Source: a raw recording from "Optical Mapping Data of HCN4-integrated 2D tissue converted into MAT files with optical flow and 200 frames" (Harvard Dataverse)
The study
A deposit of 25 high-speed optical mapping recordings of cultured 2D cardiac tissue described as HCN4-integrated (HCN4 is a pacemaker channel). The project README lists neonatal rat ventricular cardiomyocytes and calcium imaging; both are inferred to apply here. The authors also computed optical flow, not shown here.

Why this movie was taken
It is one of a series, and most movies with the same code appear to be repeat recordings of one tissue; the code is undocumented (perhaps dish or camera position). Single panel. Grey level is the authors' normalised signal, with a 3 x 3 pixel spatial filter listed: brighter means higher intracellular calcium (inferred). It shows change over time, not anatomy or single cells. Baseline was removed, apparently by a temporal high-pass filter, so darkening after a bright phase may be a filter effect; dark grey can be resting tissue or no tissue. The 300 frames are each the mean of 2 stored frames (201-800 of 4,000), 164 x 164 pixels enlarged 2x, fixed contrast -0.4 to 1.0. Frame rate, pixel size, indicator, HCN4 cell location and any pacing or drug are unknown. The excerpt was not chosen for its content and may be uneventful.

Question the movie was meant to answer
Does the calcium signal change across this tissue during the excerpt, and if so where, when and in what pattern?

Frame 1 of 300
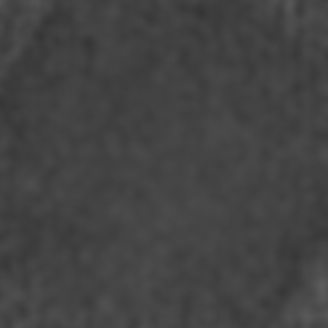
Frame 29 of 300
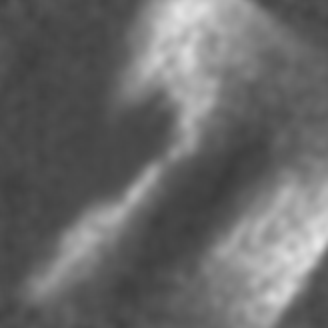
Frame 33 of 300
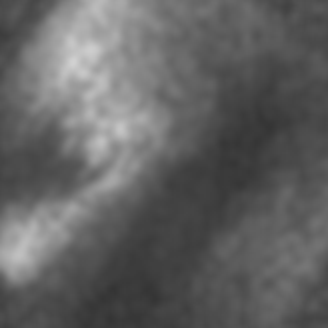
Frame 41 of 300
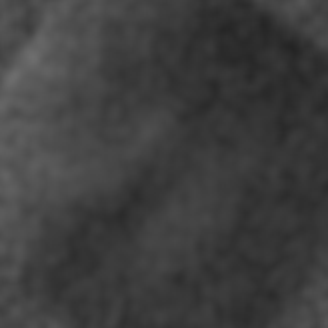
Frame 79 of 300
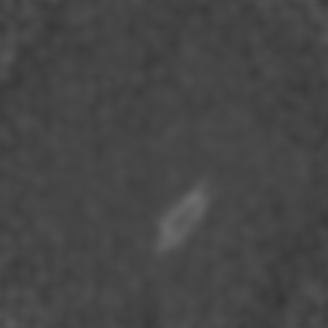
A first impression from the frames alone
Conduction across the presumed fibre axis is several-fold faster near the rim than beside the focus, so one uniform anisotropy cannot explain the route. Frames: between frames 154 and 160 the upper front sweeps across the presumed fibre axis over a large part of the field, while the flank beside the focus advances only slightly. By eye from the contact sheets, spread across the axis near the rim approaches the speed along the axis near the focus. A concave notch therefore forms in every beat. Established knowledge: a point source in a uniform anisotropic sheet gives a convex, roughly elliptical front, without a notch. Inference: the sheet varies in space. A slow strip may run across the fibres through the focus, or the cells may turn to follow the upper-right edge and form a fast lane along it, as cells at culture borders often do. If the slow strip contains the HCN4 cells, their depolarised resting potential (fewer available sodium channels) or poor coupling could slow it. This goes beyond the notes' choice between transverse conduction and weak coupling.

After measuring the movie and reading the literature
Slow core, not fast rim, shapes each wave
In one sheet of beating heart cells the calcium wave creeps sideways out of a weak-signal patch where it starts but moves three to five times faster in the same sideways direction near the edge, so each of the twelve measured beats in three recordings leaves by the two ends of the patch and curls back around its side.

What failed comes first. No model fitted to recording 1232 predicts recording 1209 of the same tissue (best R2 0.33, and -0.91 for the one preferred here). Staining, pacing and voltage recording, which the cause needs, cannot be done from these files. All four recordings are one tissue, without a control.

The observation itself holds. The front advances at 2.2 px/frame on the upper-left flank of the focus, 7.5 at the inner rim and 11.2 at the outer rim, in 4 of 4 beats and by four ways of timing the upstroke; the contrast is present in all 3 other recordings. At the inner rim the front moves within 5 degrees of the cross axis, so this is not merely an oblique front.

One uniform anisotropy cannot explain it. The best such model misses by 4.9 frames. A uniform excitable sheet with the real outline, which includes curvature effects, gives a rim/flank ratio of at most 1.5 and no notch, against 3.2 and 5.1 observed.

The reader's mechanisms need changing. Matched positions on both sides of the focus are equally fast (3.9 and 3.7), so the rim is not special. A strip across the fibres fits poorly, and edge-aligned cells are not supported by signal texture. An elongated slow core fits best; with its centre left free it lands within 4 px of the focus (R2 0.92). It still makes too shallow a notch (0.83-0.88 against 0.74), and speed keeps a weak link to the edge, so it is a simplification.

The route follows. In 12 of 12 beats of 1232, 1216 and 1228 both ends of the core fire before its sides. In 3 of 3 beats of 1209 only the rim end leads, after a creep of 8-9 frames up the core. Rim speed is then like that of 1232, but tissue nearer the core is slower (2.8 against 3.9), so the change is not confined to the core.

Filtering and pair averaging act over a few pixels and frames and could not bend a front this way (inference); weak core amplitude could partly reflect normalisation.

Slow pacemaker tissue driving neonatal rat muscle is known (TBX18, 3 against 17 cm/s; PMC6864514). The record says nothing about the route and no paper from it was found. What remains new is the two-ended exit that becomes one-ended, in one tissue. Whether the core holds the HCN4 cells is untested.

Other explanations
1. Fast lane along the upper-right rim from edge-aligned cells (about 10% as main cause). The edge lies at -35 deg but signal texture near it points 58-78 deg, with coherence 0.11-0.28 against 0.26-0.42 in the two flanks. A model with rotation toward the rim by a free angle reached R2 0.58, better than the -0.04 of my first 90-deg attempt, but at a 211-deg turn with too deep a notch (0.51), so not edge alignment. Adding a rim term to the core model gained 0.05 frame. Texture is not anatomy: weaker alignment at the rim remains possible.
2. Slow strip across the fibres through the focus (about 5%). Best R2 0.47, and the strip had to widen to a half-width of 62 px. Rim-graded cross-axis speed 0.40; all-edge-graded 0.51.
3. Oblique front only (<5% at the inner rim): a check.
4. Small-source curvature in a uniform sheet (<5%). Excitable-medium simulations with real outline gave rim/flank 1.4-1.5 inner and 1.2 outer, solidity 0.98, against 3.2, 5.1 and 0.74 by the same measure. Generic kinetics, two anisotropies.
5. Calcium lagging voltage in the core (minor). Rise 1.8 against 1.4 frames; contrast survives all four timing criteria. Voltage was not recorded.
6. Processing. Pair averaging and 3 x 3 filtering blur over 2 stored frames and a few pixels, while the delays are many frames over tens of pixels; a per-pixel temporal filter or normalisation cannot bend a front; excerpting could only choose beats, and every beat measured agrees. The weak core amplitude could partly be a normalisation effect. No exactly repeated frames were specifically reported by my check, whose printout was cut off.

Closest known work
Nearest opened: PMC6864514 (Grijalva 2019, passages read). TBX18-induced pacemaker cells from neonatal rat myocytes: TBX18 monolayers conduct at 3 against 17 cm/s in control; calcium crosses the TBX18 source at 6.5 against 10.9 cm/s, attributed to lower Cx43. Same: slow pacemaker tissue, neonatal rat muscle, calcium mapping. Differs: TBX18, spheroid sources, patterned designs. Left as new: the two-ended exit and notch in an anisotropic sheet, and its change to a one-ended exit in 1209.
PMC5644204 (passages read): seeded progenitor cells slow neonatal rat co-cultures, 5.6 against 13.4 cm/s; no pacemaker channel, electrode array.
PMC5877903 (passages read): simulated anisotropic monolayers with scattered pacemaker cells, 24.3 along and 10.4 cm/s across; reports focus positions and rates, not a slow core.
PMC10760897, PMC9703096, PMC5584965 (abstracts in a check, not opened): sinoatrial node models with insulation and discrete exit pathways.
PMC7113375 (abstract in a check, not opened): coupled non-excitable cells affect conduction velocity.

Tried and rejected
Uniform anisotropy (four starts, three start times, R2 -0.41 to -0.11); rotated fibres, across-fibre strip, rim-graded and edge-graded speed; rim term added to the core; uniform excitable sheet. Held-out prediction of 1209 failed for every model (best R2 0.33, edge-graded), so no model here is predictive. My first statement that the surroundings do not change in 1209 was too wide and is withdrawn: only the two rim zones match. The structure tensor recovered synthetic stripes (48.6 for 50 deg) with noise coherence 0.06. Whether rim cross-axis speed equals along-axis speed near the focus was not measured directly.

